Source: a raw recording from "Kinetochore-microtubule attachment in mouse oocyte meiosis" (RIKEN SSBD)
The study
The authors ask how the stability of kinetochore-microtubule attachments is regulated in space and time during meiosis I, examining Aurora B/C kinase, PP2A-B56 phosphatase, BubR1, Cdk1 and bivalent stretching.

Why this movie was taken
It is one recording from a set comparing oocytes expressing mNeonGreen-Nsl1, PP2A-B56ε-mNeonGreen or PP2A-B56ε-mNeonGreen-Nsl1. Nsl1 is a kinetochore protein, so the last fusion was presumably made to bring the phosphatase subunit to kinetochores. Which construct this oocyte had is not recorded; the file name mentions two. Left: confocal fluorescence, maximum projection of 17 planes 1.5 µm apart; green, the mNeonGreen fusion; magenta, H2B-mCherry (chromosomes). Right: transmitted light, middle plane only. Field 30 µm, 0.068 µm per pixel in the raw data. 60 frames about 15.1 min apart, 0 to 891.4 min; the stage at time 0 and any treatment are not recorded. Whole-field jumps are probably microscope re-centring. Images are smoothed (gamma 0.8), with contrast fixed per channel for this movie, so a weak channel may show mostly background; bleaching is uncorrected. Projection hides depth, and microtubules are not labelled.

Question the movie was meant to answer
In an oocyte expressing one of these fusions, where and when does the green signal appear, and how do the chromosomes behave over time?

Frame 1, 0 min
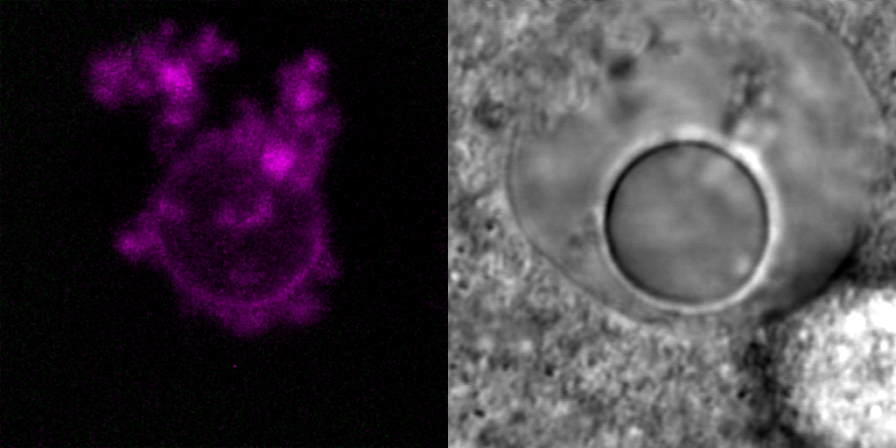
This mouse oocyte is still arrested in prophase I: its nucleus, the germinal vesicle, keeps a smooth, continuous boundary against the granular cytoplasm and holds one large round nucleolus. H2B-mCherry shows the chromatin as a shell around that nucleolus with clumps reaching into the nucleoplasm, so the homologues have not yet condensed into separate bivalents. This resembles the surrounded-nucleolus arrangement, which in other work marks fully grown, transcriptionally quiet oocytes competent to mature. The brightest clumps are probably dense heterochromatin, including clustered centromeres.

Normally, rising Cdk1 activity dissolves the nuclear envelope, the chromosomes condense into 20 bivalents, and a spindle without centrosomes assembles around them over hours. Kinetochores attach to microtubules, Aurora B/C phosphorylation destabilises those attachments, and PP2A-B56, recruited largely through BubR1, opposes it. Attachments must stay correctable early, then become stable before homologues separate and a polar body is extruded. Tethering B56ε to Nsl1 probably tests whether extra phosphatase at kinetochores stabilises them too soon.

The mNeonGreen fusion is just detectable in the cytoplasm and is kept out of the nucleus, which is darker still, so it cannot yet reach the chromosomes. The construct cannot be inferred here, and attachment has not begun.

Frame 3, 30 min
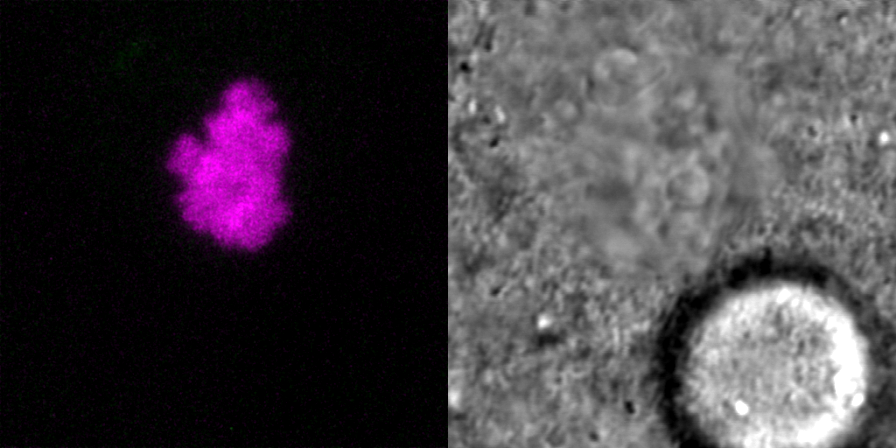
The oocyte has resumed meiosis and gone through germinal vesicle breakdown. At 15 min the nuclear boundary was already wavy and blurred in places, while the nucleolus was still whole. By 30 min both envelope and nucleolus are gone, leaving a patch of less granular cytoplasm with small round bodies, probably membrane remnants. This order fits Cdk1 activation, which in other work phosphorylates lamins and pores and shuts down nucleolar structure.

The nucleus lost its barrier before it lost its shape: at 15 min the mNeonGreen fusion, excluded at 0 min, had entered the nuclear space and become several times brighter there than in the cytoplasm. By 30 min it lies as a weak, even haze over the chromatin, with no kinetochore spots, so outer kinetochores have not yet recruited it detectably.

Once its nucleolar scaffold was lost, the chromatin collapsed within about 15 min from a broad shell into one lobed mass roughly 8 by 11 µm. H2B-mCherry is much brighter there because the chromatin is condensed and crowded together. Individual bivalents cannot be resolved; the lobes probably belong to several packed chromosomes. Early microtubules or actin may help gather them, but neither is labelled.

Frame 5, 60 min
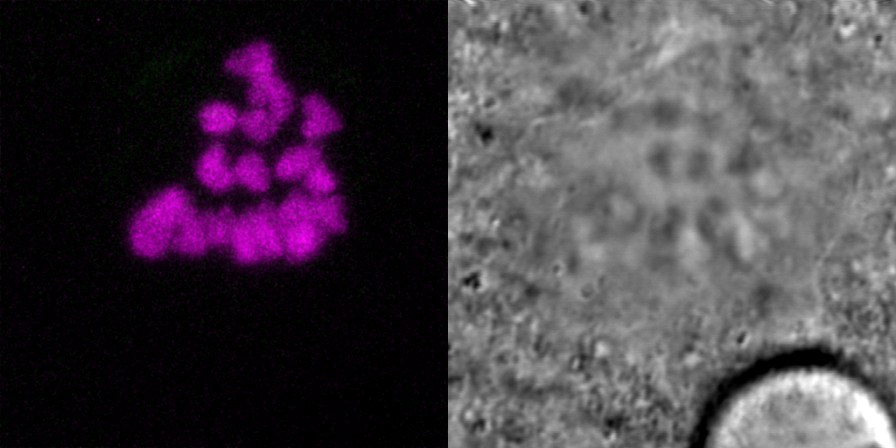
The chromosome mass has come apart into condensed, partly separate bodies, marking the move into early prometaphase. At 45 min H2B-mCherry showed the cluster loosening, with one lobe splitting off the side; by 60 min it spans about 14 by 15 µm. Several compact bodies about 2.5 µm across stand alone, probably single bivalents, while others overlap in a dense row along one edge, so all 20 cannot be counted.

This dispersal is probably driven by microtubules growing among the chromosomes into a ball. In other work on mouse oocytes, the growing array and arm-bound kinesins push chromosomes outward, and they then gather into a belt around the forming spindle. Organelle-poor cytoplasm around the chromosomes fits an early spindle region, but no poles or axis can be identified.

The mNeonGreen haze over the chromatin is thinning as the chromosomes disperse. A handful of faint points now lie on the bivalents, with none in the cytoplasm right around them, perhaps the first recruitment to kinetochores, though so few are still close to noise. A separate faint patch beside the chromosomes persists and is off-chromosome, so it is not kinetochore signal.

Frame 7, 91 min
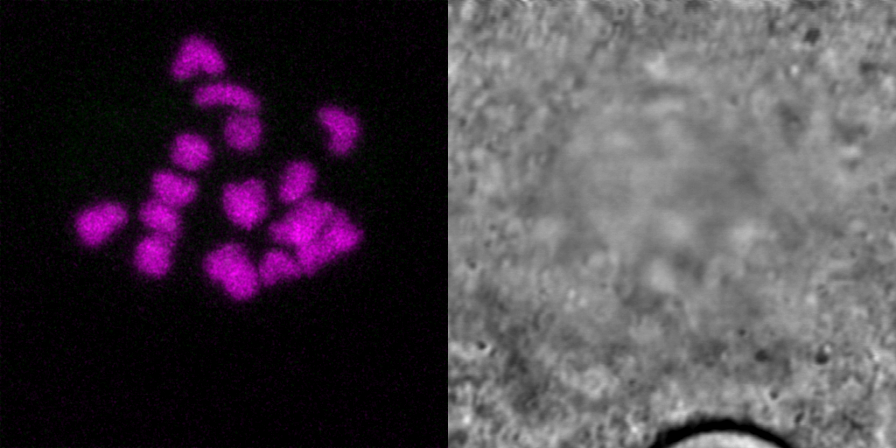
The bivalents are being pushed further apart as early prometaphase continues. Most of this happened by 76 min, when the dense row broke into smaller groups and the chromosome array widened from about 14 by 15 µm to 18 by 17 µm. By 91 min it had grown only slightly more, to about 19 by 18 µm, while individual chromosomes kept changing position and orientation. A microtubule ball growing beneath them, with arm-bound kinesins carrying chromosomes to its surface, would explain a fast expansion that then slows. The organelle-poor cytoplasm around them is consistent with that.

H2B-mCherry now shows distinct shapes: compact bodies, a chevron and a curved rod about 4 µm long, probably bivalents seen at different angles. Several still overlap at one side, so 20 cannot be counted. Their long axes share no direction, so there is no sign yet of bipolar tension or a metaphase plate.

The kinetochores have begun to recruit the mNeonGreen fusion. Faint point foci on the bivalents rise from about 12 at 76 min to about 20 at 91 min, with almost none in the cytoplasm around them. Either an Nsl1 fusion joining outer kinetochores or PP2A-B56ε recruited by BubR1 would look like this.

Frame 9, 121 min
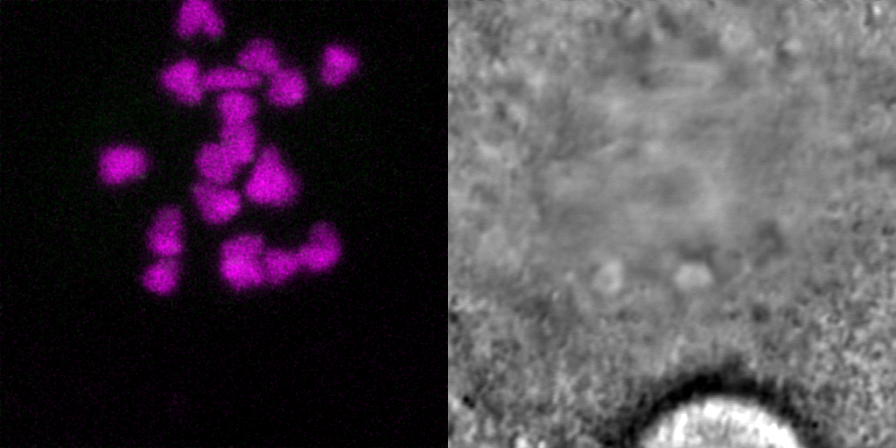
The bivalents are no longer simply spreading; they are being rearranged within the array, still in prometaphase. By 106 min the dense group at one side had come apart into separate bodies. By 121 min several bivalents had gathered into a loose column through the middle, while others remained scattered at the edges. The array is now slightly narrower, about 17 µm, and at least 20 µm long, with its outermost chromosome cut off by the field edge.

Faint streaks, roughly at right angles to this column, now cross the organelle-poor cytoplasm. They may be microtubule bundles, which would suit a spindle axis starting to emerge with chromosomes moving toward a belt around it. However, the poles are not visible and the bivalents still point in different directions, so bipolar tension is unlikely yet.

The kinetochores keep gaining the mNeonGreen fusion: foci at bivalent edges number about 24 at 106 min and 30 at 121 min, still faint but almost absent from the cytoplasm between chromosomes. In other work on mouse oocytes, PP2A-B56 builds up at kinetochores gradually through meiosis I (PMC7072534), but accumulation of newly made fusion protein could give the same rise.

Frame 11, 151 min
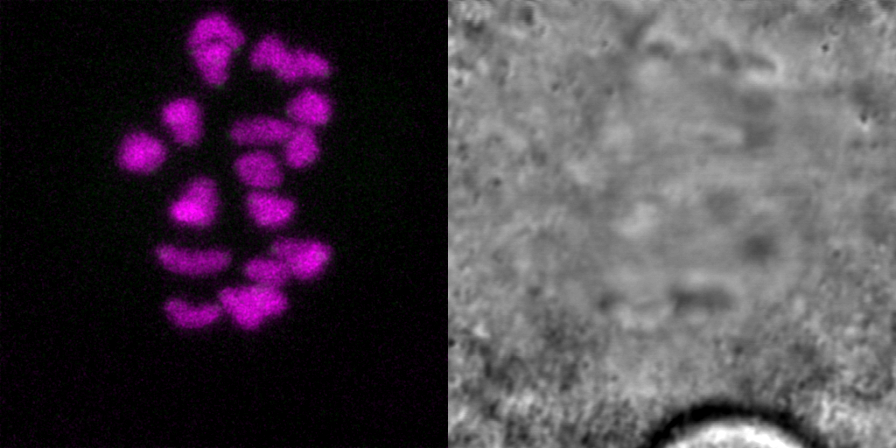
The bivalents are being drawn into a belt around what is probably an elongating, still immature spindle, as prometaphase continues. The central column did not last: by 136 min its chromosomes had separated toward the sides, so it was a passing arrangement rather than the start of a stable plate. The array stayed about 19 µm across until then, narrowed to about 14 µm by 151 min, and remained about 21 µm long.

Several bivalents now appear as rods 4–5 µm long lying across the belt, roughly parallel to the faint streaks in the clear cytoplasm. Two that stand alone carry mNeonGreen foci at opposite ends, 4–5 µm apart, so their homologous kinetochores face opposite sides and are probably beginning to stretch them. Others are still round or misoriented, so attachments are probably mixed and correctable.

About 38 faint foci now mark the bivalents, close to the 40 expected if each of 20 bivalents presents two kinetochores, each a fused sister pair. Most kinetochores have therefore probably recruited the fusion, although this does not identify the construct.

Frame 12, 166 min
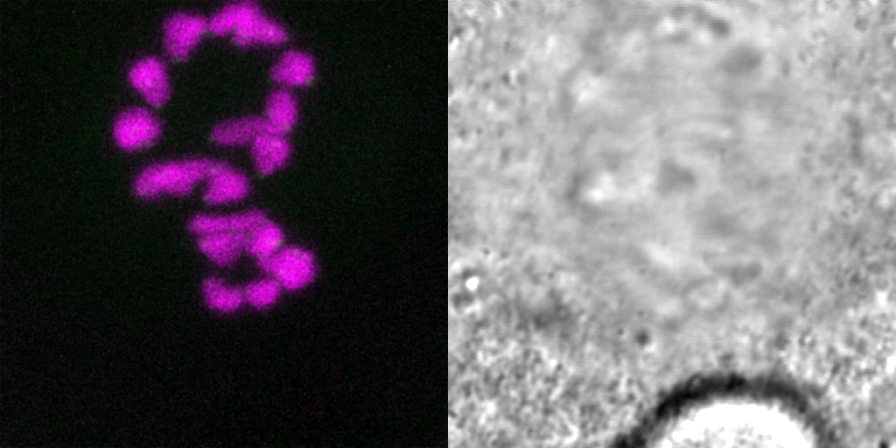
The bivalents are still in prometaphase and are being reshuffled within the belt rather than aligned. The array has hardly changed in size, about 14 µm wide and at least 21 µm long. On one half, bivalents now outline a chromosome-poor space roughly 7 µm across, while on the other they have drawn into a tighter cluster. The open arc is probably part of a belt on the surface of the microtubule mass, seen obliquely, since chromosomes held outside a dense spindle core would leave its middle empty. The cluster shows that the belt is uneven.

Two or three bivalents lie crosswise as rods 4–5 µm long, while neighbours remain round or tilted. Some homologues may be under tension, but overlap and viewing angle limit that reading, and attachments are probably still being corrected.

Kinetochores still carry the mNeonGreen fusion, with about 35 foci on the bivalents. On some rounded bivalents the two foci lie close together rather than at opposite ends, which fits chromosomes seen end-on or not yet pulled in two directions. The slightly higher background throughout comes with brighter transmitted light in the same frame, so it is probably optical rather than new protein.

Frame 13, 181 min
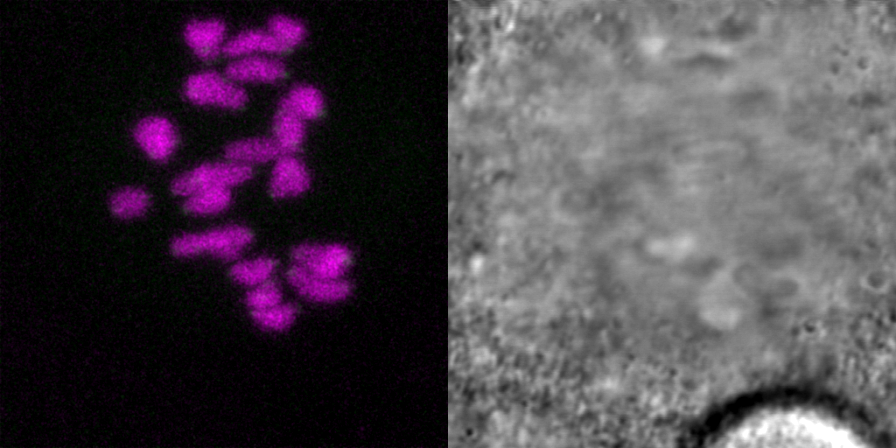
More bivalents now share one orientation, so homologous kinetochores are probably starting to be pulled toward opposite sides of the spindle, although the oocyte is still in prometaphase. At least six bivalents lie as rods across the belt, against two or three at 166 min. Most are 4–5 µm long, and one reaches nearly 6 µm, which suggests stretching, though a change in viewing angle could contribute. They run nearly parallel to the faint streaks in the clear cytoplasm, strengthening the idea that those mark the spindle axis.

The open arc has broken up as bivalents moved into its former space, so it was a passing arrangement. Alignment is incomplete: two rounded bivalents lie apart on one side and a cluster bulges out on the other, widening the array to about 16–17 µm while its length stays about 21 µm. Attachments are therefore probably mixed.

The mNeonGreen fusion marks about 37 foci, and rods that stand clear of their neighbours carry one at each end, where opposed homologous kinetochores should be. This supports bi-orientation of those bivalents. It does not identify the construct, since Nsl1 and kinetochore-bound PP2A-B56ε would both sit there.

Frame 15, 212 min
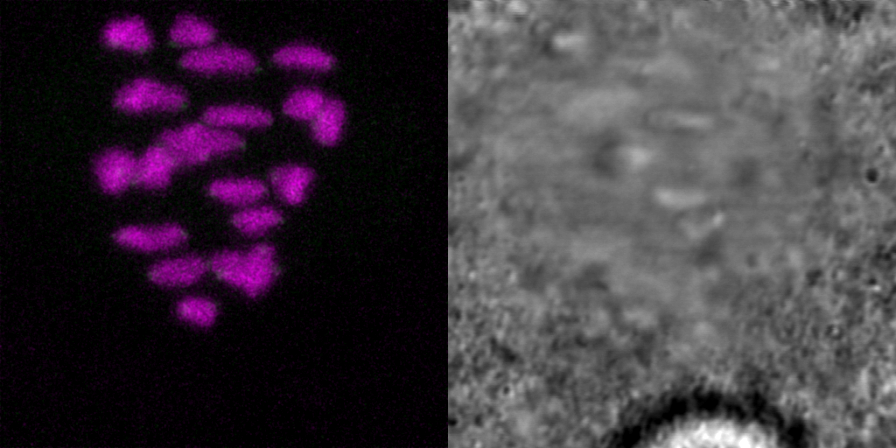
The homologous kinetochores are becoming bi-oriented before the bivalents have gathered at the spindle equator, so the oocyte remains in prometaphase. About eight or nine bivalents now lie as slim rods, mostly 4–5 µm long, along the presumed spindle axis, compared with at least six at 181 min. The gain was not steady: at 196 min neighbours were bunched and tilted, and by 212 min most had separated and lined up. Such regrouping fits attachments that are still being made and corrected.

The mNeonGreen fusion now shows this directly. About 42 foci mark the bivalents, as expected for 20 bivalents with two kinetochores each, and every elongated bivalent clear of its neighbours, about ten of them, carries foci at both ends, roughly 2.5–5 µm apart. The brightest foci stand out about twice as strongly as at 91 min. Both fusion types could localise here, so the construct stays unknown.

Congression lags behind. Bivalent centres remain spread over about 13 µm along that axis, and the array is still about 17 µm wide and 21 µm long. Rounded or tilted bivalents persist, especially toward both sides, and may be end-on, overlapping or not yet under tension. The faint parallel streaks through the clear cytoplasm support a shared axis, though no poles are visible.

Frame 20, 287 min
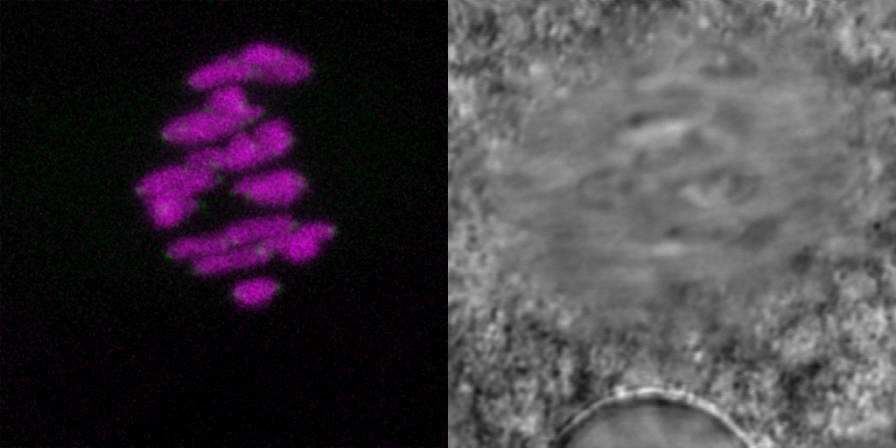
The bivalents have congressed into a loose band at the spindle equator, so the oocyte is in late prometaphase, approaching metaphase I. The array shrank from about 17 by 21 µm to 13 by 18 µm. Along the presumed spindle axis its width varied between 15 and 18 µm until 257 min, then narrowed to 13 µm by 272 min as outlying bivalents on one side rejoined the rest. Kinetochore pulling balanced by outward forces on the arms probably centred them, although a changed viewing angle may contribute. The band is still ragged and uneven, so alignment is incomplete.

The spindle has probably lengthened: the streaked, organelle-poor zone now extends well beyond the chromosomes on both sides, about 25 µm long. Some rods look up to 9 µm long, but mNeonGreen foci lie along them as well as at their tips, so these are probably overlapping neighbours rather than single stretched bivalents.

About 40–44 foci persist on the bivalents and are brighter than at 212 min, and separate rods still carry one at each end, so the fusion is at nearly all kinetochores. A weaker signal also begins to spread along the chromosome arms, probably a second, chromatin-bound pool. The construct remains unidentified.

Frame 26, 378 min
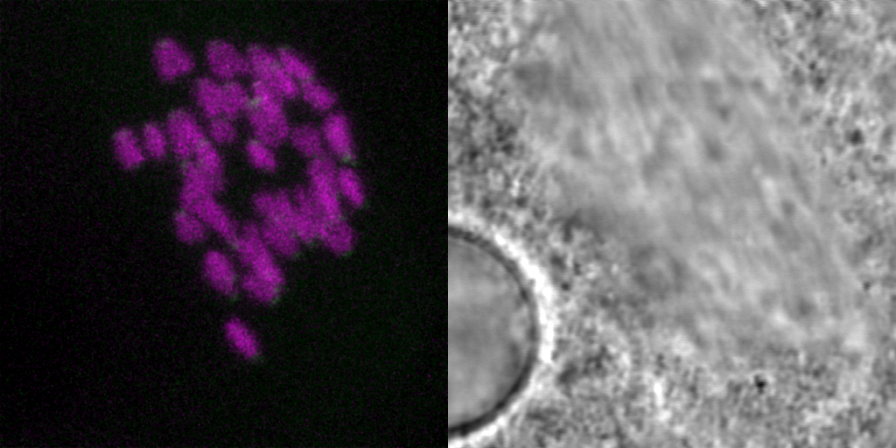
The oocyte has entered anaphase I abruptly: homologues came apart between 363 and 378 min. Until then the bivalents stayed a ragged band of rods, roughly 12 by 17 µm, without forming a tight plate. Now H2B-mCherry marks many more, smaller bodies, mostly 2–3 µm long against 4–6 µm before, as expected when bivalents split into dyads. They spread about 20 µm along the spindle streaks, not yet in two clean sets. APC/C activation has probably released separase to cut arm cohesin, although collapsing cohesion without normal anaphase is possible.

Anaphase comes about five and a half to six hours after envelope breakdown. Three other oocytes of this set took about 5.4 to 7 hours, so the timing is within their range despite the uneven band. The spindle and a large round inclusion turned together, so the whole oocyte probably rotated.

The kinetochores kept the mNeonGreen fusion throughout: about 45–50 foci until 363 min, and about 40 now on the separated dyads, near the 40 expected if each dyad keeps one fused sister-kinetochore pair. The weaker signal along the arms grew until 363 min, then dropped as the homologues separated. The construct stays unidentified.

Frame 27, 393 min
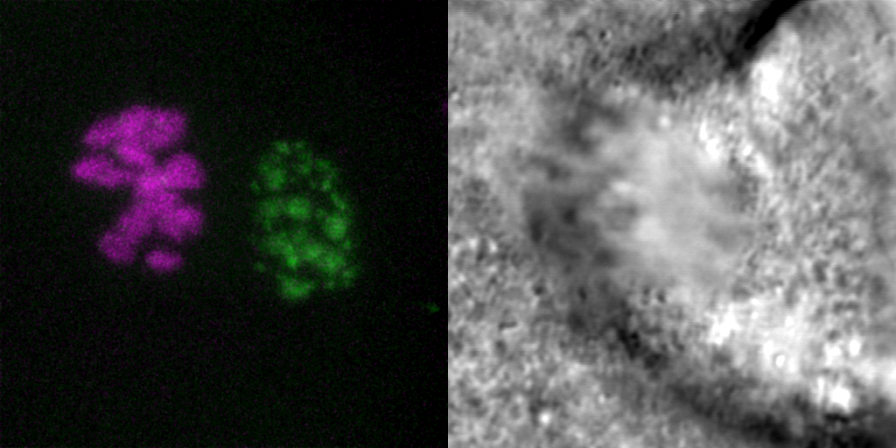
The oocyte has carried anaphase I through to the start of cytokinesis, so the scatter of dyads at 378 min was true segregation rather than failed cohesion. One set of chromosomes is packed into a mass about 9 by 11 µm. A trace of H2B-mCherry at the opposite field edge may be the other set, over 20 µm away, although the field also shifted. A deep membrane indentation now lies across the spindle region, probably the furrow cutting off the first polar body.

The mNeonGreen fusion has moved its main site from kinetochores to a strong patch of foci, about 7 by 11 µm, beside the furrow and away from the chromosomes. Only about a dozen faint foci remain on the dyads, with less than half their earlier contrast. The patch is probably the central spindle: in sibling oocytes viewed side-on, such a patch forms between the segregating sets. In mitotic cells PP2A-B56 is thought to pass in anaphase from BubR1 at kinetochores to KIF4A on the central spindle (PMC12357305). A sibling whose fusion never left the kinetochores, probably Nsl1 alone, forms no patch. This hints at a fusion containing B56ε, tethered or not. Aggregated protein remains possible.

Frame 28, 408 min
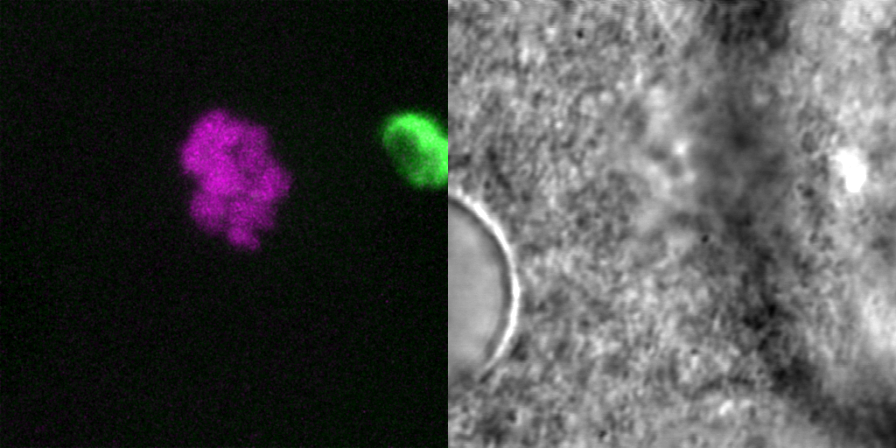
The oocyte is finishing meiosis I: the contractile ring is probably squeezing the central spindle into a midbody. The mNeonGreen fusion has gone from separate foci over about 7 by 11 µm to a bright, smooth ring or cap about 5 µm across, partly beyond the field. The foci were probably microtubule bundles seen obliquely, now gathered by the closing furrow. This ordered narrowing makes random protein aggregation less likely, although the furrow itself cannot be traced here.

The retained dyads have packed into a tighter mass, about 7 by 9 µm, and the gap to the fusion has widened from about 3 to 6 µm. The clear spindle zone between them has shrunk as granular cytoplasm moved in, consistent with meiosis I spindle disassembly. A large inclusion beside this set suggests it lies on the oocyte side; its partner is out of view.

The kinetochores have now nearly lost the fusion, with only a few points near noise on the mass. A sibling oocyte with a fusion confined to kinetochores kept clear foci after its chromosomes had packed together, so packing alone is a poor explanation. The loss fits PP2A-B56ε leaving kinetochores at meiosis I exit. It might favour the untethered form, but a sibling whose file name lists only Nsl1 fusions loses its foci too.

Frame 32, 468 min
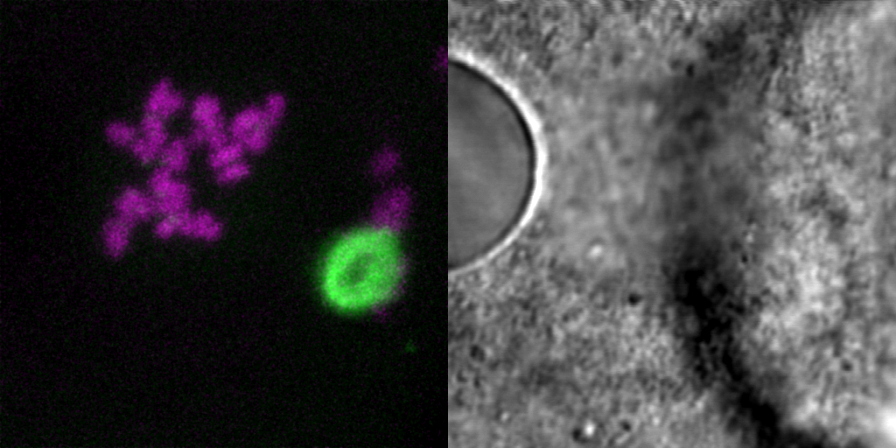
The oocyte has left meiosis I and moved directly into early meiosis II: its retained dyads stayed packed through 423 min, drew out into a bar about 10–12 µm long by 438 min, then loosened and spread over about 12 by 12 µm by 468 min. H2B-mCherry now resolves small condensed bodies, with no nucleus re-forming. Cdk1 activity, which in other work falls at anaphase I and rises again toward metaphase II (PMC12214816), is probably keeping them condensed while new microtubules push them apart. A widening organelle-poor zone around them by 438–453 min fits spindle II assembly.

The kinetochores are regaining the mNeonGreen fusion at the same time. Foci on the dyads were close to absent at 423–438 min, reappeared at 453 min and number about 20 by 468 min, roughly one per dyad. Kinetochore recruitment has therefore been switched off and on again between the two divisions, as expected if it depends on the meiotic kinase state, although packing hid some foci.

The bright mNeonGreen body persists as an elongated band, then a ring about 5.5 µm across with a dim centre. This is probably one midbody turning to face the viewer, which strengthens the central-spindle reading over aggregation. Dim H2B-mCherry bodies beside it are probably polar body chromosomes.

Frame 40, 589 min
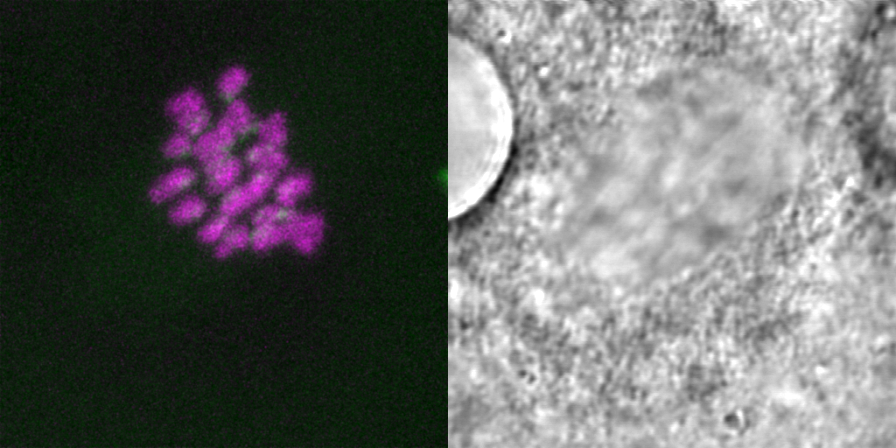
The oocyte has built a bipolar meiosis II spindle and is drawing its dyads toward the equator, so it is in late prometaphase II. At 483 min H2B-mCherry showed scattered dyads pointing in many directions. From 514 min most became rods sharing one axis, probably as sister kinetochores attached to opposite poles. The organelle-poor zone changed from roughly round at 483–529 min to an elongated, streaked body by 574 min, with its long axis along the rods. One outlying dyad, still separate at 544–574 min, is now against the others, but the band remains ragged.

The kinetochores are clearly marked again: about 25–30 mNeonGreen foci lie on the dyads from 483 min, one or two on most of them, and their contrast recovers to the meiosis I level. From 514 to 559 min the foci lie nearer the middle of the array than the chromatin does, so kinetochores face inward and arms outward. A weaker signal also spreads along the arms.

The midbody left the field rather than disappearing; a bright mNeonGreen edge, probably part of it, reappears at 589 min. Kinetochore signal suits any of the fusions, while the midbody signal still favours one containing B56ε. The background rise at 589 min accompanies brighter transmitted light, so it may not be protein.

